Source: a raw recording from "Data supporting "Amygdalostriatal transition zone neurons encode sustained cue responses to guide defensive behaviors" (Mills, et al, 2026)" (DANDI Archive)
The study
The authors image calcium in Drd1a- or Drd2-expressing neurons of the amygdalostriatal transition zone (ASt), between the amygdala and the tail of the striatum, in freely moving mice. The tasks are discrimination between a reward tone and a shock tone, or contextual fear conditioning. They ask how these neurons represent threat and reward cues and how this relates to defensive behaviour.

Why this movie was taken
It is one recording of many, not chosen for what it shows. Male Drd1a-Cre mouse K008 is in the fear-conditioned context on day 4; the same mouse was also recorded in an unconditioned context. A head-mounted one-photon Miniscope films a calcium indicator (not named) that brightens when a neuron is active. Left: fluorescence, mostly out-of-focus glow. Right: local change from each pixel's baseline (30th percentile in this clip), smoothed, with diffuse background subtracted; active cells are bright spots, and paired light and dark edges are residual motion. The movie is motion-corrected. The clip lasts 59.57 s (178 frames, about 0.34 s apart, each averaging 5 raw frames), starting 919 s into the recording. No stimuli are logged and behaviour is not shown. Scale not recorded; the picture may be rotated or mirrored.

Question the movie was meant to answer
Which Drd1a neurons, if any, change activity while the mouse is in the conditioned context, when, and for how long?

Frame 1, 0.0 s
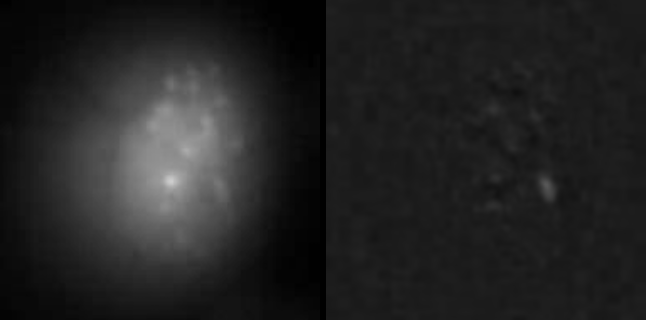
These are Drd1a-expressing neurons of the amygdalostriatal transition zone, probably mostly GABAergic projection neurons resembling the spiny neurons of the neighbouring striatum. In striatum, such cells rest at a hyperpolarized potential and fire only when convergent cortical, thalamic or amygdala input depolarizes them together; dopamine acting on D1 receptors typically raises their excitability through cAMP and PKA. Spikes open voltage-gated calcium channels, so the indicator brightens within a fraction of a second and fades more slowly as calcium is pumped out and unbinds. The recording asks whether a context associated with shock recruits particular cells of this population, and for how long.

At this moment the population is largely quiet. The raw fluorescence shows a cluster of perhaps a dozen or more labelled cells within diffuse glow from out-of-focus cells and processes, but only one, at the cluster's margin, stands clearly above its own baseline. Its calcium is already raised, so its activity began before the clip and its onset is unknown. The cell brightest in raw fluorescence shows little change from baseline, so its brightness probably reflects indicator level, focus or steady calcium rather than a new event. Fainter patches near it could be weak activity or residual motion.

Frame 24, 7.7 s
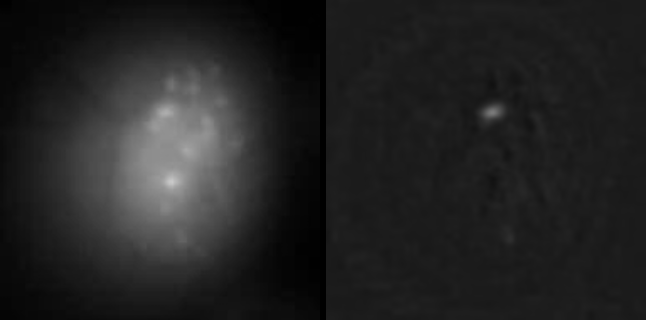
The Drd1a neurons are firing one after another rather than together, each in a brief bout. The marginal cell gave no new rise: its calcium fell steadily to about a fifth of its starting level by 6.7 s, with a time constant near 5 s, as expected if firing had stopped and calcium was being cleared. A small cell farther along the same margin gave a weak signal, rising by about 1.3 s and largely gone by 3.4 s, probably a few spikes. A second strong cell, at the cluster's far end, switched on between 2.7 and 4.0 s and then faded over about 4 s. Tissue motion peaked near its onset, but its signal outlasted the motion edges, so the activity is real. A third cell, on the opposite side of the cluster, rose between 6.4 and 7.7 s and is now the strongest, bright even in raw fluorescence.

The fast rise and slow decay suggest short spike bursts, with the fading tail partly reflecting pumping and indicator unbinding. Separate onsets argue against one shared drive to these cells; each probably receives its own convergent input. Whether context or movement drives them cannot be told here. The faint patches around the brightest cell faded within about 2 s, so they could have been weak firing or residual motion.

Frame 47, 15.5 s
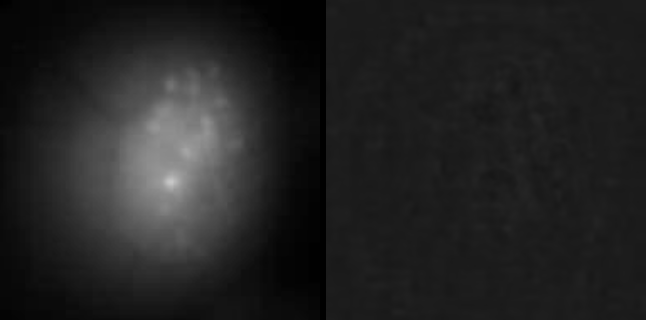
The population has returned to quiet after a few more brief, separate bouts, and one neuron has fired twice. The third cell's calcium fell quickly, dim by 9.1 s and almost at baseline by 10.4 s. It rose again, more weakly, between 11.4 and 12.8 s, and was nearly gone by 14.1 s. Both bouts decayed with a time constant near 1.4 s, so firing probably stopped and restarted; the smaller second rise probably reflects fewer spikes. As its first bout faded, an elongated cell on the cluster's other flank rose by 9.1 s and decayed more slowly, still faint at 12 s. It did not join the second bout, so the two cells need not share a drive.

A small cell near the cluster's centre also fired weakly: a compact spot rose from 13.1 s, was strongest around 13.5 to 13.8 s and was gone by 15.5 s, while the tissue barely moved. Nothing stands above baseline at 15.5 s, so the unchanged context is not holding any visible cell in sustained activity; input is probably intermittent.

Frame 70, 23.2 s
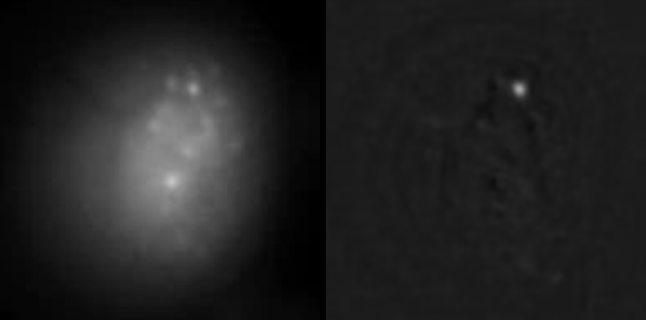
Two Drd1a neurons have now become active at nearly the same time, which softens the earlier argument from separate onsets against shared drive. First, a cell beside the one brightest in raw fluorescence gave a small, solitary rise by 16.8 s, probably a few spikes, and had faded to about a third of its peak by 18.2 s. Between 18.2 and 19.5 s, a cell near one end of the cluster and another on its flank both rose. The flank cell was already fading at 20.5 s and almost at baseline by 23.2 s. The end cell kept climbing until about 20.9 s and has since declined smoothly to roughly two-thirds of its peak, so it probably fired for about a second longer than its partner and is now clearing a larger calcium load.

A common input could have triggered both, with different strength or excitability setting duration, but one pairing could be chance. Tissue shift appeared at the same onset, as the dark patch at the brightest cell shows; this hints at movement by the mouse, but the compact, decaying signals are not motion edges.

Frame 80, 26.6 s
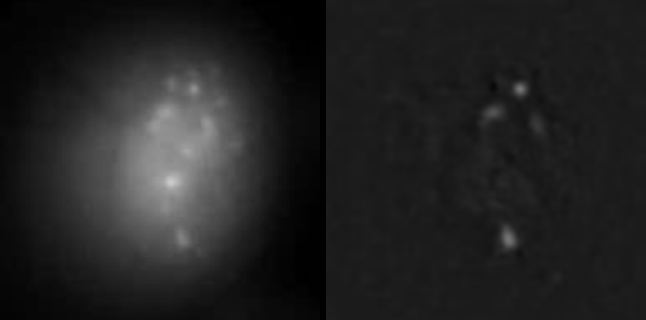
The Drd1a population is now at its busiest so far, with several neurons' calcium signals overlapping, though their onsets remain staggered. The end cell declines smoothly and is still clearly raised at 26.6 s, about 8 s after onset. Its fall follows a single decay with a time constant near 5 s, much like the marginal cell's at the start, so clearance of a large calcium load after one bout explains it without continued firing, although sparse spikes cannot be excluded.

A neighbour on the flank began rising by 23.9 s, was strongest around 24.2 to 24.9 s and has since been fading. Weak spots at the opposite margin rose just before it and mostly cleared by 25.6 s, suggesting a few spikes at most. The cell toward that end that fired near 3 s then began again faintly at 25.9 s and rose sharply by 26.6 s, when the third cell, last active near 12 s, also fired again.

These two fired about 4 s apart on their first bouts but almost together now, so any input they share is not fixed. About a dozen independent onsets in this time would be expected to give one or two such near-coincidences, so chance is a sufficient explanation.

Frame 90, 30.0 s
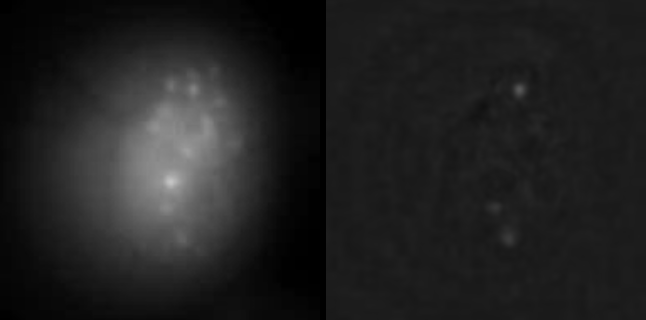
The cluster of overlapping activity has broken up after recruiting one more cell, and most of these neurons are now clearing calcium while one stays elevated. The last to join, between the cell brightest in raw fluorescence and the opposite end, is the cell that fired weakly at 16.8 s; it rose between 26.6 and 27.3 s and peaked near 27.6 s, at nearly twice its earlier level. The tissue shifted during its rise and may have exaggerated its size, but its signal outlasted the motion edges, so it probably fired. The third cell peaked near 27.3 s and was almost at baseline by 28.9 s, whereas the opposite-end cell faded more gradually and is only faintly raised now.

The original end cell is the strongest at 30.0 s but has fallen to about a quarter of its peak. It dipped during the tissue shift and partly recovered as the tissue returned, so this small rebound is no sign of renewed firing. Cells here clear at different rates, with time constants from about 1.5 s to 5 s, so its long signal may reflect slow clearance rather than persistent input. The two cells seen rising at 26.6 s did so before this shift, so if it reflects movement, it need not have triggered them.

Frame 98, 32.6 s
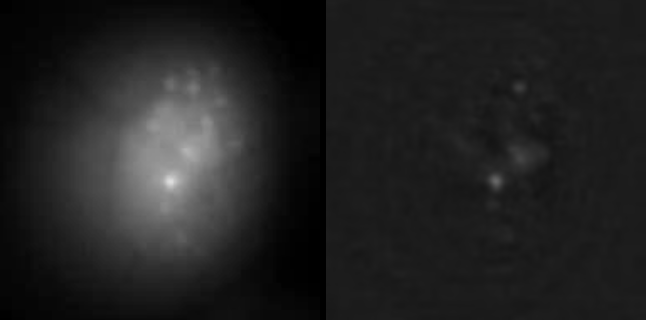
The cell brightest in raw fluorescence has probably just fired for the first time in this clip. Its signal jumps between 32.3 and 32.6 s as a compact spot, and it also brightens in the raw image. Such a bright cell is especially sensitive to a small focus shift, so the next few seconds matter: a slow decay would confirm a calcium event.

Just beside it, the small central cell that fired weakly at 13.5 s rose again by about 31.0–31.3 s. By 32.6 s a stronger and much broader glow had spread over this area, which suggests out-of-focus cells or dendrites, or several neighbours together, although tissue movement may contribute. The small cell's earlier start means these signals did not begin together, but a building local input could have reached them in turn.

The opposite-end cell and the cell that joined at 27.3 s have nearly returned to baseline. The original end cell is dimmer but still faintly raised about 14 s after onset, still on the same smooth decay, so slow calcium clearance is a sufficient explanation.

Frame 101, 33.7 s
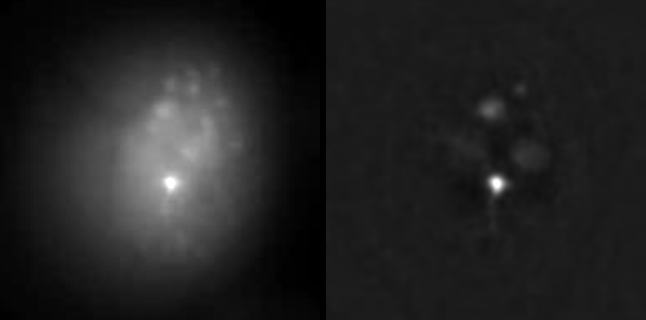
The cell brightest in raw fluorescence is firing strongly, with calcium climbing through 33.3 s to the highest level of any cell so far and staying near it at 33.7 s, though display clipping at its core hides the exact peak. Accumulation over about a second suggests a train of spikes outpacing calcium clearance. A thin process trailing from its soma brightens too, clearest from 33.3 s; it is probably a dendrite, where back-propagating spikes could open calcium channels, though an axon or another cell's neurite is possible. This graded rise makes a brief focus shift unlikely, although the decay is still to come.

A second cell, near the original end cell, was barely visible at 33.0 s, then rose clearly by 33.3 s and further by 33.7 s. It overlaps the third cell's position but is rounder and slightly displaced, so it is probably a neighbour lying partly over it rather than the same neuron. It joined nearly 1 s after the first, so any shared input recruits them at different delays. The broad central signal persists as a smooth, rounded patch, favouring an out-of-focus cell over motion, and a fainter glow has risen on the brightest cell's other side. The original end cell keeps fading, so the new activity has not re-engaged it.

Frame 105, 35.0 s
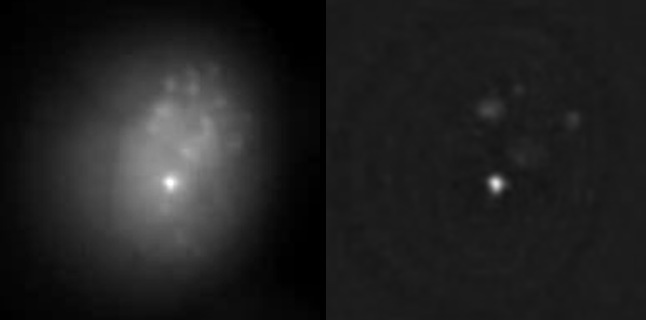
The brightest Drd1a neuron is now clearing its calcium, and this smooth decline from 33.7 to 35.0 s supplies the decay needed to confirm a spike-driven event rather than a focus shift. It is still strongly raised, so firing has probably slowed or stopped, with pumping and indicator unbinding setting the pace.

Its process fades sooner, faint by 34.0 s and almost invisible by 34.7 s. Thin neurites generally clear calcium quickly because they have much membrane for their volume, but a weak signal would also sink into the background first.

The neuron near the original end cell and the broad central source decline too, the latter more completely, suggesting that the drive behind this episode has waned. The original end cell is almost at baseline.

Meanwhile the small cell at the flank's outer margin, which fired weakly at about 1.5 s, appears again by 34.7 s and strengthens by 35.0 s, without obvious motion edges. Its return supports real activity in this faint cell. It starts while the others fade, so recruitment remains staggered, probably through separate or delayed input.

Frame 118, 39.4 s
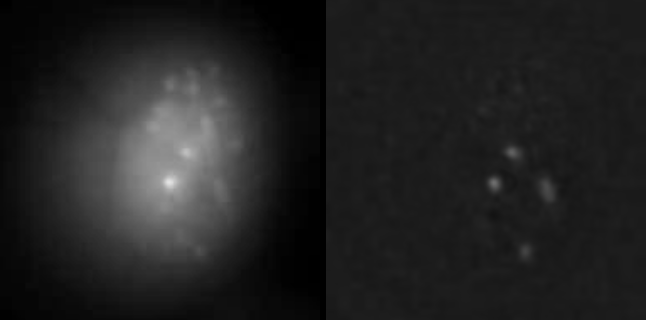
Two Drd1a neurons, one near the centre beside the brightest cell and one on the flank, have fired as a pair: both rise between 35.7 and 36.3 s, are strongest near 37.0 s and then fade slowly. The flank neuron is the marginal cell whose calcium was already raised at the start of the clip, so it has been re-engaged after some 30 s. Its elongated shape recurs, perhaps a soma with a proximal dendrite, or two touching cells. The match in timing is the closest so far and is compatible with shared input, but with this many separate bouts a few matched onsets are expected by chance. If these cells are GABAergic, as is probable, direct excitation of one by the other is unlikely.

The brightest neuron does not join them. Its calcium keeps falling with a time constant near 4 s and no second rise, and is still raised about 6 s after its peak, as expected when a large load is cleared, although some continued firing cannot be excluded. The flank cell that rose at 34.7 s has more than halved by 36.3 s, and the neuron near the original end cell clears more gradually.

By 39.4 s a cell not seen active before has switched on toward the opposite end, beyond the one that fired at 26.6 s, about 3 s behind the pair.

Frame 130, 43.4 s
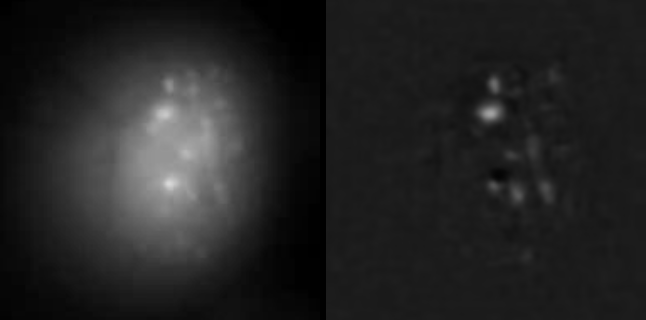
The Drd1a neurons are being recruited in a staggered run, with new bouts starting before earlier ones have cleared. The newly active cell toward the opposite end peaks near 40.0 s and is almost at baseline by 43.4 s. The elongated flank source that fired near 9 s, perhaps a cell with its dendrite, appears again by 40.0 s and is strongest near 40.7 s. Tissue moved at its onset, but its slow fade and familiar shape favour real activity. The cell just beyond the brightest neuron also gives a weak rise near 40 s, its third bout. At the original end, a cell rises sharply between 40.7 and 41.4 s and declines after about 42.1 s, while a cell beside the brightest neuron climbs from 42.1 to 42.7 s.

Between 42.7 and 43.4 s, a neuron near the original end, probably the one active at 33.3 s, becomes the strongest, bright even in raw fluorescence, which suggests a dense spike burst. The flank member of the earlier pair also brightens again while its central partner keeps fading. If this is renewed firing, any input they shared was temporary; however, tissue shift, marked by the dark patch beside the brightest cell, could contribute.

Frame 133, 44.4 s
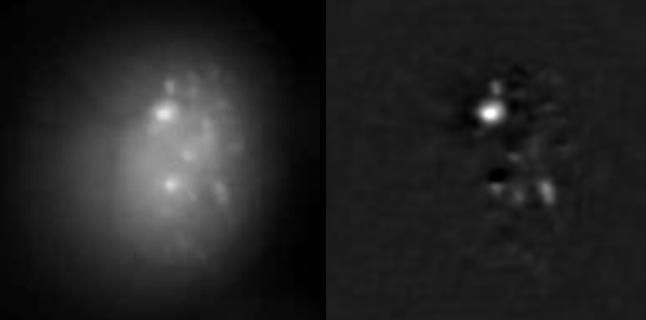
The neuron near the original end is in an intense bout. Its calcium climbs steeply from 43.4 to 44.1 s and stays near that level at 44.4 s, so it has probably fired a spike train for about a second, with entry now roughly matching clearance, though display saturation could hide a further rise. It also becomes one of the brightest cells in raw fluorescence. The dark surround that grows with it is probably a product of background subtraction and is not evidence that it silences its neighbours.

The flank member of the earlier pair keeps rising through 44.1 s as a compact spot, which favours renewed firing over tissue shift, although the dark patch beside the brightest cell shows that some displacement persists. Its rise overlaps the end neuron's, so shared input is possible. Meanwhile the cell beside the brightest neuron fades, as does the elongated flank source, so any such drive is selective and does not reach the whole population.

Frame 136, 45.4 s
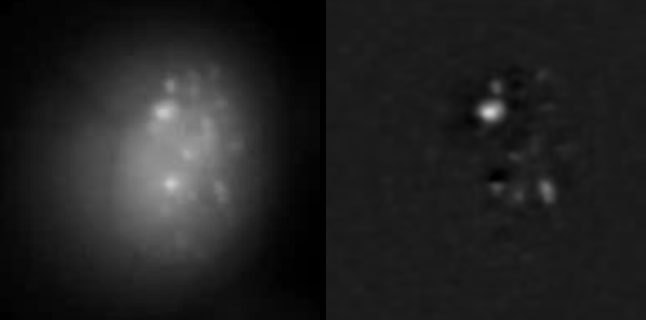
The neuron near the original end has passed its peak and is clearing calcium. Its signal falls gradually from 44.4 to 45.4 s, in raw fluorescence as well as above baseline, so its spike train has probably slowed or stopped after about a second of dense firing. It remains the most strongly raised cell, as expected if calcium removal and indicator unbinding lag behind the end of firing; a few continuing spikes could also be slowing the fall.

The flank neuron that had brightened again also dims, but only slightly, and the weaker source between it and the brightest cell fades too. These overlapping declines fit a shared input that has waned, but separate bouts ending close together would look the same.

No new neuron is clearly recruited, so the staggered run pauses here. The brightest cell shows no new bout: its paired dark and light edges persist, indicating lasting displacement rather than a change in its firing.

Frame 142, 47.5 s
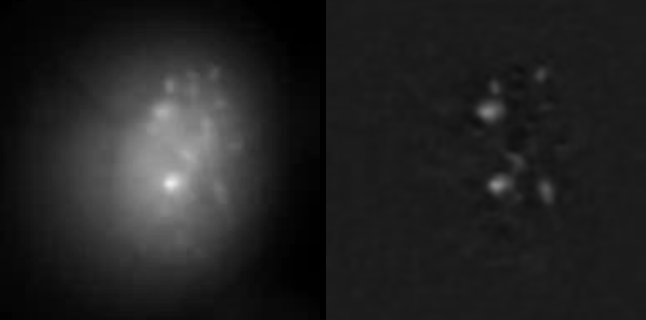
A bout is starting at the position of the cell brightest in raw fluorescence, but probably in a neighbour that overlaps it, while the neuron near the original end is still clearing its calcium. The new signal emerges by 47.1 s and by 47.5 s is a rounded spot clearly above baseline, brighter in the raw image too. It is broader than the soma that fired at 32.3 s and centred about half a cell's width to one side of it, which points to a second neuron lying partly over the first; tissue shift, which has moved this area since 43 s, is less likely to explain the different size. The dark edge disappears as this spot fills it. A decay is needed to confirm the event.

Beside it, a thin, curved signal strengthens at the site of the small central cell that was active near 13.5 and 31.3 s, so that cell may be firing again. It lies on the opposite side from the process seen at 33.3 s and is not the same neurite.

A small neuron at the original end rose between 45.4 and 46.1 s and then faded slightly, probably after a few spikes. The strongly active end neuron and the flank neuron decline smoothly with no new rise, so recruitment has resumed in other cells.

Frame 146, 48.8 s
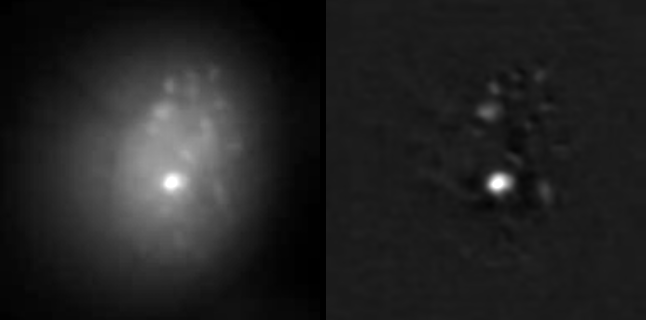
The neuron overlapping the brightest cell is firing strongly. Its calcium climbs at every step from 47.5 to 48.8 s, in raw fluorescence too, with no plateau yet, although display saturation could hide one. This graded climb of more than a second, while neighbours only fade, makes a shift in tissue position or focus an unlikely cause and points to a sustained spike train with calcium entry outpacing clearance. Growth is strongest on the side away from the soma that fired at 32.3 s, and the process that brightened below that soma stays dark, so the original cell is probably not driving this rise.

The curved signal beside it dims as the spot brightens, as expected if the small central cell is clearing calcium after a few spikes, although background subtraction near a bright soma could exaggerate the fading. A very faint line on the other side emerges from 48.1 s and could be a neurite.

The end neuron and flank neuron keep clearing calcium, so whatever drives this bout is not visibly re-engaging them.

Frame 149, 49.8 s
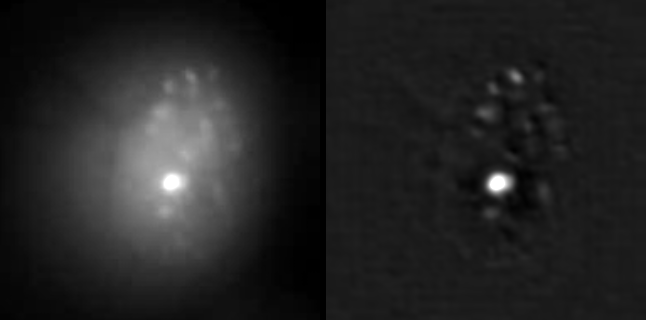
The neuron overlapping the brightest cell is still in its bout, now more than 2 s long, while two other Drd1a neurons join from opposite sides of it. The saturated core keeps widening through 49.8 s, now on the side of the original brightest soma, so that soma may be starting to fire as well, although the cell just beyond it brightens at the same time. On the neighbour's own side the signal is levelling off, so its calcium entry probably now roughly matches clearance; the clipped display hides the true peak.

At the original end, a neuron rises steadily from 49.1 to 49.8 s. Just beyond the brightest cell, toward the opposite end, the cell last seen active near 40 s is barely visible at 49.5 s and clear by 49.8 s, in raw fluorescence too. Their onsets fall within about a second of each other but well after the overlapping neuron's, so an input shared by all three would need different delays or thresholds.

The strongly active end neuron and the flank neuron keep clearing calcium. The faint line I suggested might be a neurite fades while the spot climbs, which weakens that idea.

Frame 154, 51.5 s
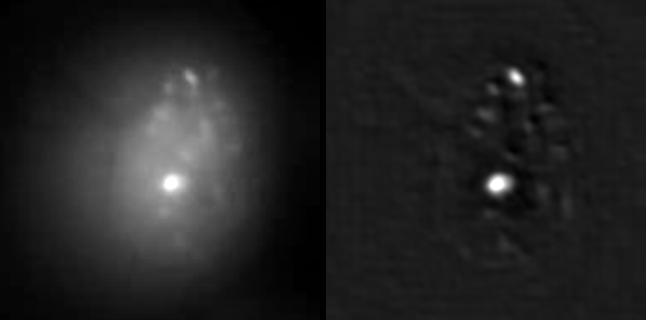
The neuron at the original end is now in a sustained bout. Its calcium climbs at nearly every step from 49.8 to 51.5 s and brightens in raw fluorescence too, so more than 2 s after onset its spikes still bring in calcium faster than it is cleared. This ramp is slower than the jump at 43.4 s, which suggests steadier firing at a moderate rate.

The neuron overlapping the brightest cell has passed its peak: its side of the saturated spot dims steadily after about 50 s, the decay that confirms a real bout. The side of the original brightest soma holds almost level over the same time, so that cell probably is active at a moderate level, with clipping hiding the two cells' true levels.

The cell just beyond the brightest one fades from about 50.1 s and is almost at baseline by 51.5 s, as expected after a few spikes. These neurons thus began within about 3 s of one another but now diverge, so any shared trigger did not set how long each fired. Faint streaks along the far flank could be residual motion or weak out-of-focus activity.

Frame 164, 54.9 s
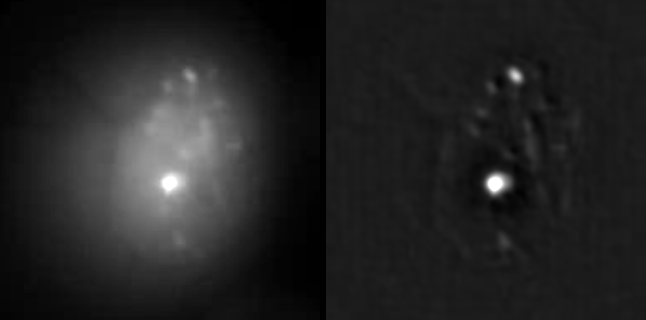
The brightest Drd1a neuron itself has now fired, on top of the calcium left by its overlapping neighbour. From 52.5 to 53.5 s the saturated spot grows only on the side of the soma that fired at 32.3 s, while the neighbour's side keeps fading. The thin process below that soma reappears by 53.2 s, is faint at 53.8 s and is almost gone by 54.2 s. It brightened in both of this soma's strong bouts and not when the neighbour alone was climbing, which supports its being this cell's dendrite, loaded by back-propagating spikes. The spot narrows slightly by 54.9 s, so calcium entry has probably slowed.

Just before, between 51.5 and 52.2 s, two small neurons rose almost together: the one toward the opposite end, in its third bout, and the faint one at the flank's outer margin, also in its third. Both then faded, probably after a few spikes. They had fired separately before, so chance could explain the pairing. The original-end neuron peaked near 52.2 s and now declines gradually, still raised about 6 s after onset. The elongated flank source of 9 and 40 s begins to brighten again from 54.5 s; tissue motion adds dark edges to it.

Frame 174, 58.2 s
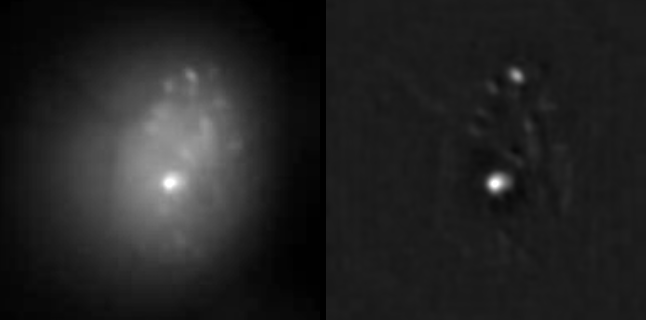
The population is winding down. The brightest Drd1a neuron is now clearly clearing calcium, its side of the saturated spot shrinking at nearly every step from 54.9 to 58.2 s, so the firing near 53 s has probably slowed or stopped. The merged signal remains the strongest about 5 s later, as expected after large loads in two overlapping cells, though sparse spikes could also slow the fall. The original-end neuron dims gradually with no new rise, still raised about 9 s after onset, with the slowest decay of any cell here. The small neuron toward the opposite end is almost at baseline.

Two weaker cells have fired meanwhile. The small central cell beside the brightest one, active near 13.5, 31.3 and 47.5 s, strengthens to about 56.5 s and fades by 58.2 s; the dark patch beside it shows some displacement, but its return to the same compact spot favours a few spikes. The elongated flank source brightens to about 55.5 s and decays over about 3 s, with the same outline and decay as in its earlier bouts near 9 and 40 s. No strong new recruitment follows, so the drive to these cells is probably waning.

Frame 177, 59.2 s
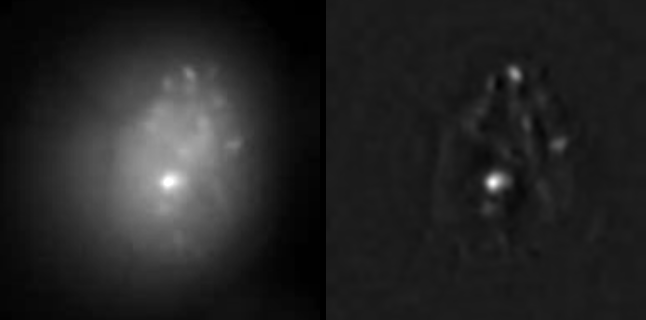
Two Drd1a neurons may be starting new bouts just as the clip ends, so my view that drive was waning needs softening. A cell on the flank not seen active before is faint at 58.9 s and clear by 59.2 s, in raw fluorescence too. A weaker source just beyond the brightest neuron, at the site of the cell active at 16.8, 27.3, 40 and 49.8 s, also emerges by 59.2 s. Light and dark edges spread along the cluster's margins at the same time, so the tissue shifted. The flank cell's compact brightening favours spikes, but the weaker source is less certain, and too little of the clip remains to see a decay.

The brightest neuron and the original-end neuron dim slightly, with no sign of renewed firing, so they are probably still clearing calcium.

Over this minute, different subsets were recruited at staggered times, and several cells fired more than once. That fits intermittent, selective input. The same mouse's Drd1a neurons show similarly staggered bouts, some lasting over 10 s, in a clip from the unconditioned context, so this pattern alone is not evidence of threat.

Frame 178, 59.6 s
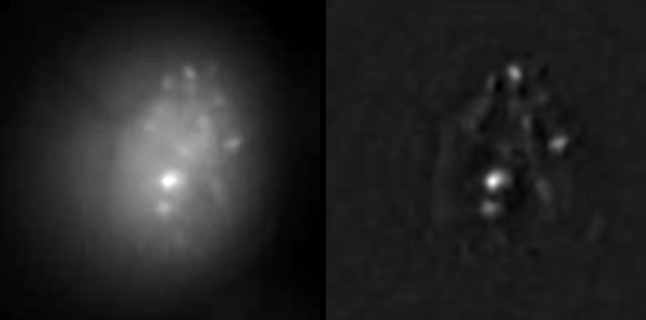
The neuron just beyond the brightest cell, toward the opposite end, is probably firing, so I was too cautious about it at 59.2 s. Its calcium signal strengthens clearly in one 0.34 s step into a compact spot with the shape it had in its earlier bouts, and it now stands out in raw fluorescence too. The flank cell rises by a similar amount with no sign of a plateau, so both are probably still taking in calcium. Both were already emerging at 59.2 s, which makes this another near-coincident pair on separate sides of the brightest cell. A shared input could have reached both, though such pairs are no more frequent in this clip than independent firing would give.

The tissue is still displaced, as the light and dark edges near the original end show, and this may exaggerate both rises. A fainter, elongated flank signal strengthens alongside, close to the flank neuron of the 36 s pair; it could be firing again, but with this displacement that is uncertain. The brightest neuron and the original-end neuron show no clear new rise, so this drive, like earlier ones, appears selective. The clip ends before any decay, leaving the length of these bouts unknown.

